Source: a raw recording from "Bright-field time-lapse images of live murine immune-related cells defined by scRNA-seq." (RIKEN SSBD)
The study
Single live mouse cells were filmed in bright field, then isolated by an automated cell picker and profiled by single-cell RNA sequencing, which gave each cell its type. One set covers three cell lines (T cell, leukemia, hematopoietic progenitor); another covers primary blood CD4+ T, CD8+ T and B cells.

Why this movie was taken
It is one of many recordings collected to pair the live appearance of a cell with its sequencing-defined type; it was not chosen for a particular event. This cell was assigned to the T cell line; the file name suggests that the three lines were imaged as a mixture. No treatment, stimulus or control is recorded; medium, temperature and substrate are unknown. Nikon Ti2-E, 20x objective, one focal plane, no fluorescent marker: grey levels are optical contrast and depend on focus. 30 frames, 1 min apart, 0 to 29 min. The field is a 32 x 32 µm crop, enlarged 4x (0.08 µm per pixel as shown; original 0.32 µm), with fixed contrast and no frames dropped or averaged. The crop appears to be re-centred on the cell in each frame (inferred), so travel across the dish cannot be read.

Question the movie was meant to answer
What do the outline, size and internal bright-field texture of this cell look like over 29 min, and do they change?

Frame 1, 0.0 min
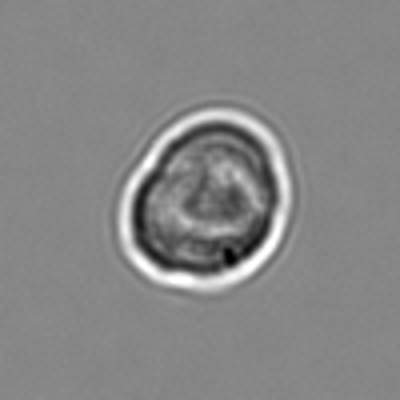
This is a single mouse T-line lymphocyte, a suspension cell whose shape reflects a balance between membrane tension, the contractile actin-myosin cortex beneath the membrane, and internal pressure. In lymphocytes generally, a large nucleus fills most of the volume, leaving a thin cytoplasm that holds the mitochondria, vesicles and centrosome. When cortical tension is even, the cell rounds up; where the cortex weakens or actin polymerises locally, it can bleb, ruffle or polarise into a leading edge and a uropod. With no stimulus recorded, the movie probes how much of this remodelling occurs at baseline over 29 min, in a cell whose identity comes from its RNA.

At the start the cell is compact and mildly oval, about 13 by 11 µm on an oblique axis, with a continuous, sharply refracting border that suggests an intact membrane. It has no lamellipodium, uropod or cleavage furrow, so it is neither clearly polarised nor dividing in two. Its slight elongation and two shallow indentations, however, show that cortical tension or local protrusion is not perfectly uniform. Inside, a darker central area edged by brighter bands may be part of the nucleus, although without a DNA marker its boundary is uncertain. One compact, strongly contrasting body sits just beneath the membrane, possibly a lipid droplet, a dense vesicle or attached material.

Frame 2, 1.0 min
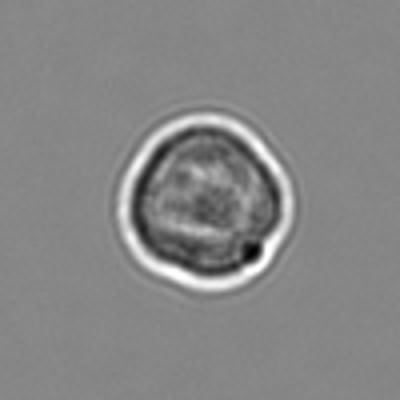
The cortex is remodelling within a minute while the cell keeps roughly the same size, so the outline is being redistributed rather than the cell clearly swelling or shrinking. The indentation on one flank has smoothed out, the one near the lower pole persists, and a new notch has formed beside the dense body, leaving a rounded-triangular outline. Local changes in actomyosin tension, with cytoplasm pushed into more compliant regions, would probably act this fast; no distinct bleb or leading edge has formed.

The dense body has shifted about 2 µm along the cell edge and now sits against the new notch. Cortical flow could carry such a body if it is tethered to the cortex or stuck outside, but the cell may also have rolled. The persistent lower notch argues against a simple in-plane rotation. The central texture has rearranged and its dark area has a less distinct border, which could reflect nuclear or organelle movement, a tilt, or a slight focus change.

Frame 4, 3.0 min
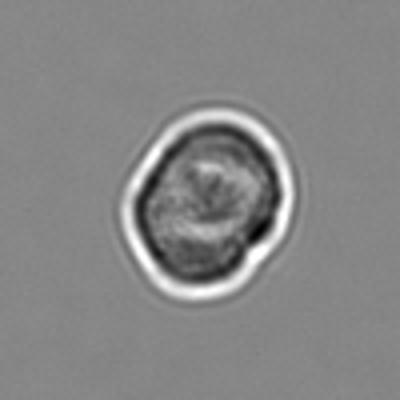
The cell cortex keeps redistributing tension without settling into a polarised shape. By 2 min the notch beside the dense body has relaxed and the one near the lower pole has almost smoothed out; by 3 min a new notch has opened on the lower-pole side of the body, about 2 µm from the earlier one, leaving a modestly elongated oval with a rounded lobe below the body. Such brief indentations probably reflect local actomyosin contraction, with cytoplasm displaced into more compliant regions. The similar projected size gives no sign of marked swelling or shrinkage, and the lobe does not yet amount to a bleb or uropod.

The dense body now lies elongated along the membrane, a further 1-2 µm around the edge, so the notch has passed from one side of it to the other. The body remained strongly contrasting while the outline was nearly smooth, so a notch alone does not explain its contrast. It may be a deformable vesicle, attached material or a membrane fold turning in view. The central dark area and the lighter band below it keep roughly their orientation, favouring local cortical movement over whole-cell in-plane rotation, although a tilt remains possible.

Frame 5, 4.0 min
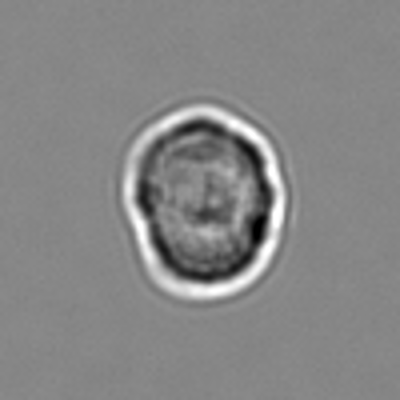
The cortex moves its sites of inward pull within a minute: the notch below the dense body has largely opened out, while shallow indentations have appeared on the opposite flank and above the body, and the upper pole has drawn up into a blunt peak. Several weak, short-lived actomyosin contractions, with cytoplasm pushed into the compliant stretches between them, would probably produce this scalloped outline. The two flank indentations are shallow and at different levels, so they do not resemble a cleavage furrow, and the peak is too broad to call a protrusion. The cell is slightly narrower at similar length, which a small tilt could also explain.

The dense body stays in place but turns to follow the straightened membrane, suggesting that it is held at the cortex or surface; its earlier travel has paused. Inside, the dark central area keeps its lower edge but loses its bright upper border, from organelle or nuclear rearrangement, or from a focus change.

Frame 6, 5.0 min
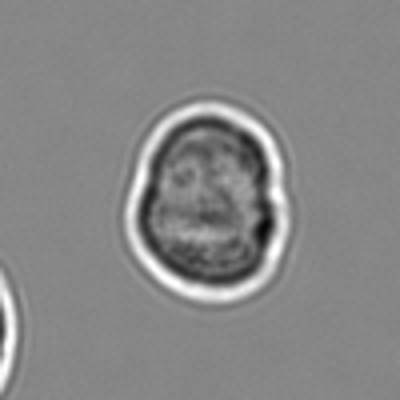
The cortex is now drawing in on both flanks at nearly the same level, giving the cell a shallow waist between a narrower upper lobe and a broader lower one. The earlier kink on the flank opposite the dense body has bulged back out and an indentation now sits about 4 µm nearer the upper pole, while the notch above the body has deepened. A partial band of actomyosin contraction, pushing cytoplasm into the lower lobe, could do this, but two independent contractions could too. The waist is too slight to indicate cytokinesis. The blunt peak has rounded off, so it was transient.

The dense body and the central dark band barely move while the indentations shift, which argues against in-plane rotation. The lighter band and granular lower region beneath it stand out more, and a small ring-like feature appears in the upper lobe, perhaps a vesicle or nuclear structure, although focus could reveal either. A neighbouring cell's edge enters view without contact, so touch does not explain the reshaping.

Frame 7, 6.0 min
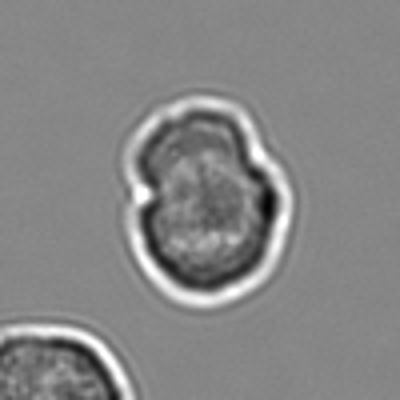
The waist is tightening into an oblique constriction that separates a smooth upper lobe from the granular cell body. The shallow indentation opposite the dense body has sharpened into a cleft about 1 µm deep, while the other flank's indentation lies about 3 µm nearer the upper pole. Their persistence as a pair makes a linked actomyosin band more plausible, though separate contractions remain possible. Contraction would push fluid cytoplasm into the upper lobe, and the cell is about 1 µm longer. The granular material, perhaps including the nucleus, stays mostly below the waist, as in early amoeboid polarisation. The lobe's new small dent shows its front is still uneven, and a mitotic furrow is not established.

The dense body has resumed its travel, about 2 µm toward the upper pole. It and both indentations shift in the same rotational sense by unequal amounts, and the central texture fits the previous minute best after a turn of about 20° in that sense, much like the body. Partial in-plane rotation with local reshaping is therefore likely, although the lower light band itself stays roughly level. The neighbour is nearer but still not touching.

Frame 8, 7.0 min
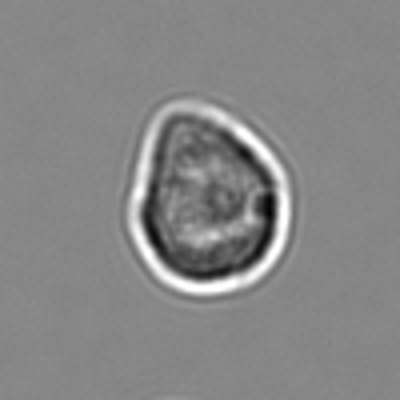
The cell has released its constriction within a minute, so the waist was a passing contraction and not the start of division. The deep cleft has relaxed to a faint bend and the indentation above the dense body is gone, leaving a teardrop with a taut, nearly straight flank on each side of a narrow upper end. The upper lobe has drawn in and the cell is about 1 µm shorter. Probably the actomyosin at the waist relaxed while tension rose across the lobe, pushing cytoplasm back into the broad end; a tilt could also reduce the outline. Granular texture now reaches into the narrow end, which weakens my suggestion of early amoeboid polarisation.

The dense body holds its place as the indentations vanish, favouring local cortical change over rotation this time. It now projects farther inward, with a light rim joining the inner band, which better fits an internal vesicle or droplet, though a membrane fold or focus change remains possible.

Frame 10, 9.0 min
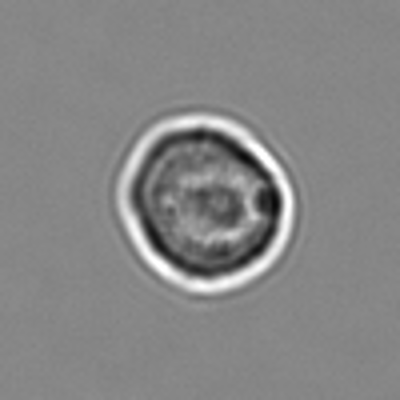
The cell recovers a nearly round shape in two minutes after briefly forming a bleb-like cap, so its shape swings remain reversible. At 8 min the cell body rounded out and a smooth cap, about 2 µm deep, occupied the upper pole above a curved internal boundary, flanked by shallow shoulders. Granular material that reached this end at 7 min lay below the boundary. This fits a small bleb, where membrane lifts off the cortex and fluid fills the gap while the old cortex holds organelles back, although a fluid-filled lobe or a tilt could look similar. By 9 min the cap has merged into the outline and texture again lies near that pole, probably as the cortex rebuilt and tension evened out. The cell is about 1 µm shorter and 1 µm wider than at 7 min, suggesting redistribution rather than swelling.

The dense body stays put while a notch beside it opens and closes, and it keeps its inward light rim, still favouring an internal inclusion. The dark central area, again bordered by light bands, may be the nucleus coming back into clear view.

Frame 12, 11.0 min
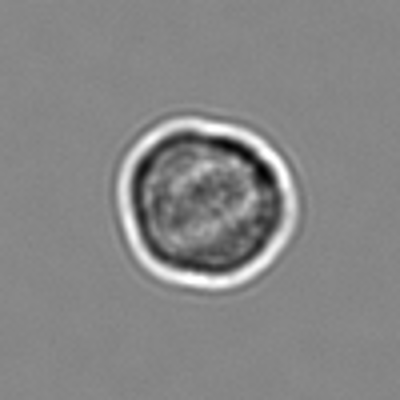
The cell makes another brief inward pull and recovers, while its surface and interior now seem to turn together. At 10 min the cortex folds into a notch over the dense body, with a broad shoulder bulging below it. By 11 min the notch has almost flattened, leaving a nearly round cell of similar size with a slight dent at the upper pole. This again fits short-lived actomyosin contraction, with no sustained front or uropod.

The dense body travels about 2 µm toward the upper pole, and the light bands bordering the dark centre tilt in the same sense by a roughly similar angle, perhaps 25-30°. Partial in-plane rotation of the cell therefore explains this step better than cortical slippage alone, though organelle rearrangement could mimic it.

The body has flattened against the membrane and lost its distinct inward rim, which weakens my preference for an internal inclusion. A membrane fold is again a serious alternative, as is a droplet turning or leaving focus.

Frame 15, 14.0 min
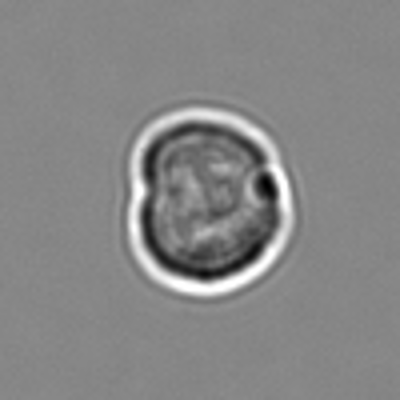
The cell rounds up, then constricts again within a minute, repeating the waist cycle of 5-7 min. At 12 min the flank opposite the dense body flattens into a shallow facet. By 13 min the outline is a smooth oval, and by 14 min it has a notch on each flank, one just above the dense body and a deeper one about 2 µm lower on the opposite side. The cell is about 1 µm longer and 1 µm narrower than at 11 min, so cytoplasm is probably squeezed along the axis by a partial actomyosin band or two paired contractions. Both lobes contain texture, and the earlier waist relaxed, so this is not evidence of cytokinesis.

The dense body drifts back about 1 µm by 13 min as the inner light bands become more level, consistent with a small reverse rotation. It then stays put while the notches form, so that step is local cortical change. It tightens to a dot, then enlarges with a light inward rim as the adjoining notch deepens, leaving both a membrane fold and an inclusion pushed inward possible. The upper inner band breaks up while the lower one persists as a fainter, tilted line, through internal deformation or a focus change.

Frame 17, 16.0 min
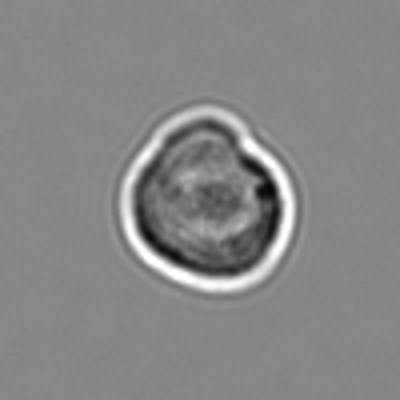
The cell is releasing its mid-level waist and is now constricting nearer the upper pole, pushing out a small lobe about 7 µm wide and 2-3 µm high. At 15 min both flank notches had shallowed to about half their depth, the one opposite the dense body still clear, and a separate shallow dip had appeared closer to the pole. By 16 min both waist notches had gone, that dip had deepened to about 0.5 µm and a shoulder faced it. At least on the dense-body side, a new contraction therefore explains the change better than a sliding band. The cell is about 1 µm wider at similar length, consistent with cytoplasm returning to the broad end. Texture enters the lobe's base, so this may be a cortex-squeezed lobe rather than a clear bleb, and it is not yet a stable front.

The dense body stays put but shrinks as its notch disappears. Its persistence along smooth membrane favours an inclusion or attached material over a simple notch fold, though the notch may alter its apparent size. The dark centre regains its lighter borders, suggesting reversible internal deformation or refocusing.

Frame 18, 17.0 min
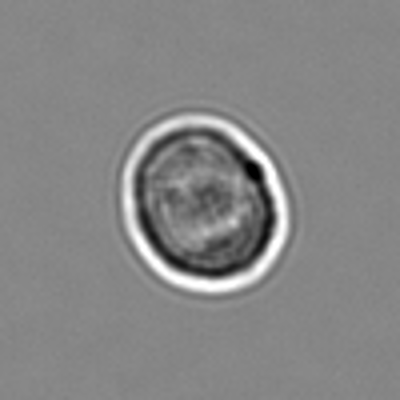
The cell has drawn its small lobe back into the body within a minute, so this too was a reversible squeeze and not a stable front. The notch and the facing shoulder are gone, leaving a slightly oblique, smooth oval with texture close to the upper pole. Relaxation of the local actomyosin contraction, with cytoplasm flowing back, would probably do this. The cell keeps its long dimension, about 12.5 µm, but is about 0.5 µm narrower and its projected area falls by only about 4%, which rounding in depth, a tilt or a focus change could explain, so volume loss is not established.

The dense body moves about 2 µm toward the upper pole, near where the notch was, and flattens along the membrane. The interior turns the same way by only about 10°, less than half the body's angle, which favours movement at the cortex with a little whole-cell rotation. The outline now forms a slight outward corner over the body, with a shallow dip on either side. That weakens a simple inward notch fold further and suits an inclusion or attached material.

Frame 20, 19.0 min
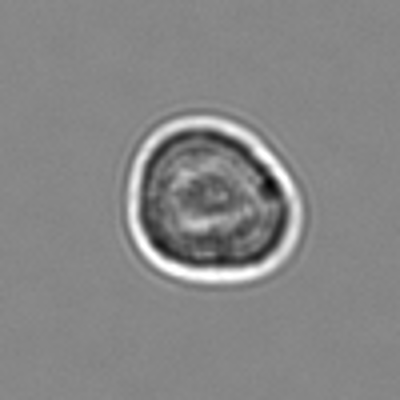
The cell makes another quick indentation and recovery, then spreads its cytoplasm sideways. At 18 min a narrow notch, only about 0.2 µm deep, opens on the poleward side of the dense body, and the shoulder carrying the body bulges outward. By 19 min the notch has flattened into a nearly straight flank and the lower pole has flattened too, leaving a rounded triangle about 1 µm shorter and 0.5 µm wider than at 17 min. Brief local actomyosin contraction, followed by tension shared over longer stretches of cortex, would probably do this; no polarised front or furrow forms.

The dense body rounds up with a light inward rim while the notch is open, although it sits on the bulging shoulder and not in the fold, which again favours an inclusion or attached material. By 19 min it has slipped back about 1.5 µm toward the lower pole, blurred and lost most of its rim. The inner bands tilt the same way by a similar or slightly smaller angle, roughly 12° against 16°, so modest cell rotation explains most of the step, with perhaps some cortical slippage; the blurring could be a focus change.

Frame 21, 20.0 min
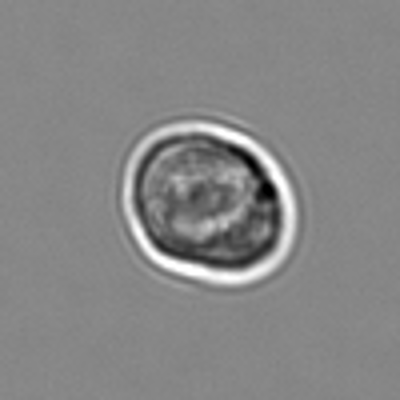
The cell relaxes the taut flank that carries the dense body and draws in mildly elsewhere, changing from a rounded triangle to an oblique oval of similar projected size. That flank now bows smoothly outward, and the flat lower pole has become a long, nearly straight slanting edge. A small shift in actomyosin tension, with cytoplasm moved along the oblique axis, would probably do this. No front or furrow forms.

The dense body stays within about 0.5 µm of its place and regains its sharp contrast, so its earlier blurring was reversible and probably due to focus or orientation. It now joins a dark crescent about 2-3 µm long beneath the poleward membrane. This may be a shallow membrane fold, submembrane material or a tilt effect, so a fold is again possible there. The lower inner band tilts back past its earlier slope while the body stays put, favouring internal deformation, or slippage beneath the cortex, over rigid rotation.

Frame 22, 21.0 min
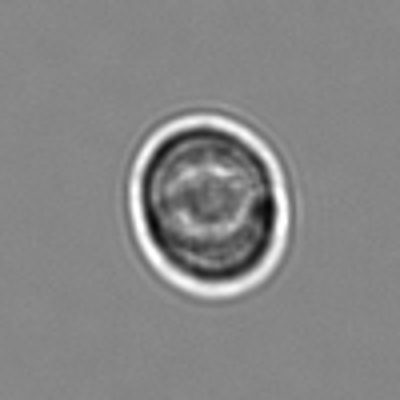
The cell smooths its cortex and turns its long axis about 35-40° toward the pole-to-pole direction, becoming an upright oval of similar projected size. The straight, slanting lower edge rounds out and only a faint bend remains beside the dense body, probably as local actomyosin tension relaxes and cytoplasm shifts toward the poles. No front or furrow forms.

The dense body moves a little over 1 µm toward the lower pole, and the lower inner band levels in the same sense, each turning roughly 15-20°. Modest in-plane rotation therefore explains part of this step, with reshaping supplying the rest. The dark crescent has largely gone while the body persists, so the crescent was more likely a shallow fold or tilt effect than lasting submembrane material.

Light bands now almost encircle the dark centre, a zone about 6 by 5 µm. That is small for a whole lymphocyte nucleus, so it may be part of the nucleus or a clearing among organelles; focus could also sharpen it.

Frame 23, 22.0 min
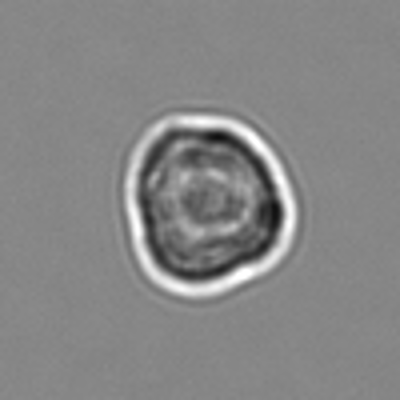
The cell loses its smooth oval within a minute as its cortex draws in at several sites, another burst of reshaping without polarisation. A shallow dent forms between the lower pole and the dense-body flank, the upper pole flattens with a slight dip, and the opposite flank bends faintly inward. Cytoplasm probably shifts into the compliant stretches between these local actomyosin contractions, pushing the dense-body flank into a rounded shoulder. The cell is about 1 µm wider at similar length; this does not establish swelling, because its depth is unseen. No furrow or stable front forms.

The dense body follows the shoulder outward by nearly 1 µm and flattens along the membrane, losing its inward rim. The lower inner band stays nearly level, so rotation explains little of this step. The dark centre becomes smaller and rounder, about 5 by 4 µm, through internal deformation or a focus change, which makes it less reliable as a nuclear outline. A small bright-edged feature, perhaps a vesicle or membrane fold, appears near the opposite flank.

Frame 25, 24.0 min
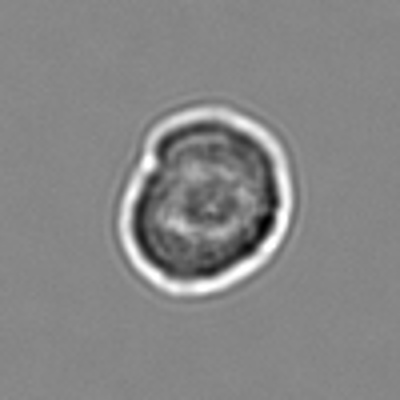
The cell moves its strongest inward pull onto the flank opposite the dense body. By 23 min the upper pole has rounded out, the lower dent has smoothed into a slanting edge and a shallow dip has opened midway along that flank. By 24 min the dip is gone and a sharp cleft sits about 4 µm nearer the upper pole, where the outline had bulged outward a minute before. A fresh actomyosin contraction there, as the first relaxed, is probably simpler than a dip sliding that far, though fast cortical flow could do it. Projected size stays similar. Only a tiny kink faces the cleft, too little for a division furrow.

The dense body stays put at 23 min while the interior turns by about 10° on its own, so the two are not rigidly linked. By 24 min the body shifts about 1 µm toward the lower pole and flattens, and the interior turns the same way by a similar angle; slight whole-cell rotation is plausible there, but too small to carry the cleft. The bright-edged feature vanished by 23 min, favouring a fold or focus effect over a lasting vesicle. The dark centre breaks up again, through internal deformation or focus.

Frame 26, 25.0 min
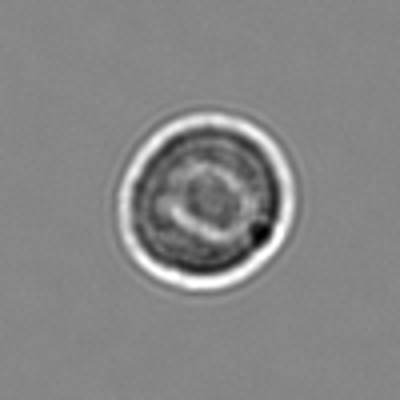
The cell releases its cleft and rounds up within a minute, so even this sharp inward pull was a passing contraction. The cleft flank now bulges smoothly, the kink facing it has gone, and the outline is nearly circular, about 1 µm shorter at similar width. Local actomyosin probably relaxed, letting tension even out around the cortex. The slightly smaller projection fits rounding in depth, so water loss need not be involved.

The dense body moves about 1 µm toward the lower pole, and the lower inner band tilts in the same sense by perhaps 20°, somewhat more than the body. Modest rotation with some internal slippage would explain both, but rotation cannot erase a cleft. The body also rounds up and projects inward with a light rim, although no notch adjoins it, only a slightly flattened membrane. That again favours an inclusion or attached material over a fold.

Light bands again border a dark centre about 4-5 µm across, so its break-up was reversible, through internal deformation, orientation or focus.

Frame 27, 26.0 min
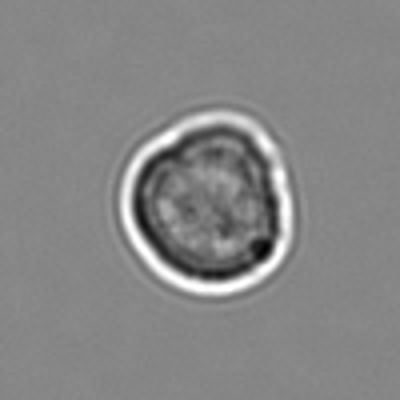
The cell breaks its roundness within a minute by drawing in on both sides of the upper pole, setting off a broad, low lobe about 8 µm wide. The two dents are about equally shallow, near 0.2 µm. The one opposite the dense body lies on the side that had just released its cleft, and once the interior's turn of roughly 20° since 24 min is allowed for, it falls almost where that cleft was, so this stretch of cortex may be contracting repeatedly. The lower edge opposite has tightened into a nearly straight slant. Paired actomyosin contractions or a partial band would probably do this, with cytoplasm pushed toward the poles; the cell is about 0.5 µm longer at similar width. Texture enters the lobe, which fits a squeezed lobe better than a clear bleb. No furrow or stable front forms.

The dense body moves about 1 µm toward the lower pole and stays compact on an outwardly curved corner, again favouring an inclusion or attached material. The bands around the dark centre have broken into patches, by deformation, tilt or focus, so rotation over this last minute cannot be checked well.

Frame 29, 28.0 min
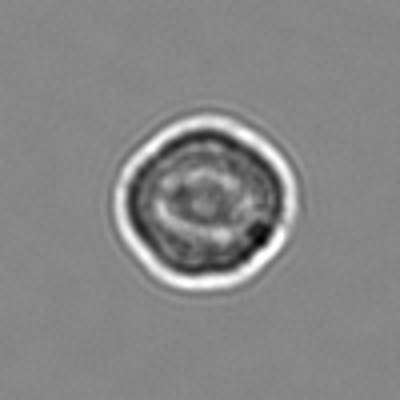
The cell drops its polar lobe within a minute, shifts its inward pull to a lower waist, then releases that too. At 27 min the upper pole is a smooth dome, with a notch on the dense-body flank and a fainter dip facing it. By 28 min both have relaxed, leaving a rounded polygon with a blunt upper pole and a shallow dip at the lower one, about 1 µm shorter and 1 µm wider. Fresh local actomyosin contractions, redistributing cytoplasm, would probably do this; no furrow or lasting front forms.

The dense body slides about 1.5 µm toward the lower pole, then returns about 2.5 µm, as the inner bands turn back with it by roughly 20°. Partial rotation with some cortical slippage explains the return. The body now has a dark tail along the membrane, so a fold beside an inclusion is possible.

The dark centre, again ringed and about 6 by 4 µm, keeps its size while turning, favouring a coherent structure, perhaps part of the nucleus. Its lighter core could be a nucleolus or a focus effect.

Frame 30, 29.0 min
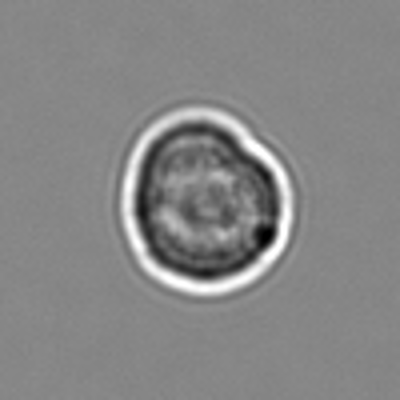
The cell ends the movie still reshaping: its cortex draws in on the dense-body flank, between the body and the upper pole, making a dent about 0.25 µm deep where the membrane was nearly straight a minute earlier. The upper end becomes a broad lobe, the dip at the lower pole bulges out, and the cell is about 1 µm longer and 1 µm narrower. Local actomyosin contraction pushing cytoplasm toward both poles would probably do this. Only a faint kink lies on the opposite flank, much lower, so this is not a division furrow.

The dense body shifts outward by about 0.3 µm and becomes compact as its tail disappears, so the tail was probably a passing fold beside a more lasting inclusion or attached material. The ring around the dark centre breaks up again, through deformation, tilt or focus.

Over 29 min the outline and texture change repeatedly, while projected area stays between about 100 and 119 µm² with no net trend. The cell shows no lasting polarity, division or clear net swelling; the cause of this activity remains unknown.

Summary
This T-line cell behaves as a soft body under a contractile cortex. Local actomyosin contraction probably pulls the membrane inward, cytoplasm moves into more compliant regions, and relaxation restores a rounder outline. The movie shows the shape changes; the molecular cause is inferred.

The cell begins mildly oval, about 13 by 11 µm, and remodels within a minute. A waist develops at 5-6 min, with a cleft about 1 µm deep, and releases by 7 min. A smooth, bleb-like cap appears at 8 min and merges back by 9 min. After near-rounding at 11-13 min, a second waist forms at 14 min, is half relaxed at 15 min and gone by 16 min, when a small polar lobe forms; it retracts by 17 min. Further indentations come and go at 18, 22 and 24 min, with near-round recovery at 25 min. Another lobe forms at 26 min, a lower waist at 27 min, and a shallow dent is present at 29 min. Beneath these minute-scale changes the cell also rocks slowly: the dense body sweeps about 100° around the edge toward the upper pole by 17-18 min, then about 90° back by 27 min. No stable front, uropod or division forms.

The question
The movie answers this clearly for outline, partly for size and texture. The outline changes repeatedly and mostly reversibly, from mildly oval (0 min) to waisted (6 min), lobed (16 min), irregular with several dents (22 min) and indented again (29 min). Length from pole to pole ranges from about 11 to 14.5 µm and width from about 10.5 to 12.5 µm; projected area stays between about 100 and 119 µm², highest at the 6 min waist, with no net trend. Depth is unseen, so constant volume is not shown. Internal texture is a dark centre with lighter patches or bands, distinct at 0 and 22 min and broken at 6 and 29 min. A dense peripheral body is visible throughout. Activity is not uniform within the line: another T-line cell, from a different plate, stays round for 29 min although it too has a dark body near its edge. One cell cannot show whether these features distinguish T-line cells from the other lines.

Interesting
1. The flank opposite the dense body repeatedly forms a cleft or dent (6, 14-15, 24 and 26 min). From 15 to 24 and 24 to 26 min its position follows the turn of the interior to within a few degrees; the 6 min cleft fits less well, by about 15°. This could mark one weak or contraction-prone cortical region. The dents between the dense body and the upper pole (6, 16, 18, 29 min) also recur, but at no fixed distance from the body. Confidence is moderate, with few events. Imaging F-actin and myosin with a surface landmark, then inhibiting myosin, would test it.

2. The dense body and the interior sometimes turn together (about 27° each at 9-11 min, about 42° each at 20-25 min), so in-plane rotation explains most of those steps. At 0-5 min the body moves about 40° with no matching turn inside, and at 17 min it moves more than twice as far as the interior, so something also slips between edge and interior. A tether to flowing cortex is one explanation; in detached Dictyostelium, cortical actomyosin flows while beads on the surface stay put [PMC12849310], so a body merely stuck outside need not be carried. I am confident in the movement, less in the mechanism. Three-dimensional imaging with membrane, lipid and cortical labels would identify the body and separate flow from rotation.

3. The ring around the dark centre disappears and returns (21-29 min). Across the movie internal contrast tends to fall when the outline is indented, with no clear matching change in the bright border. That favours the nucleus or surrounding organelles deforming or tilting with the cortex over a simple focus drift, but does not exclude focus. DNA and mitochondrial labels with z-stacks would distinguish these.

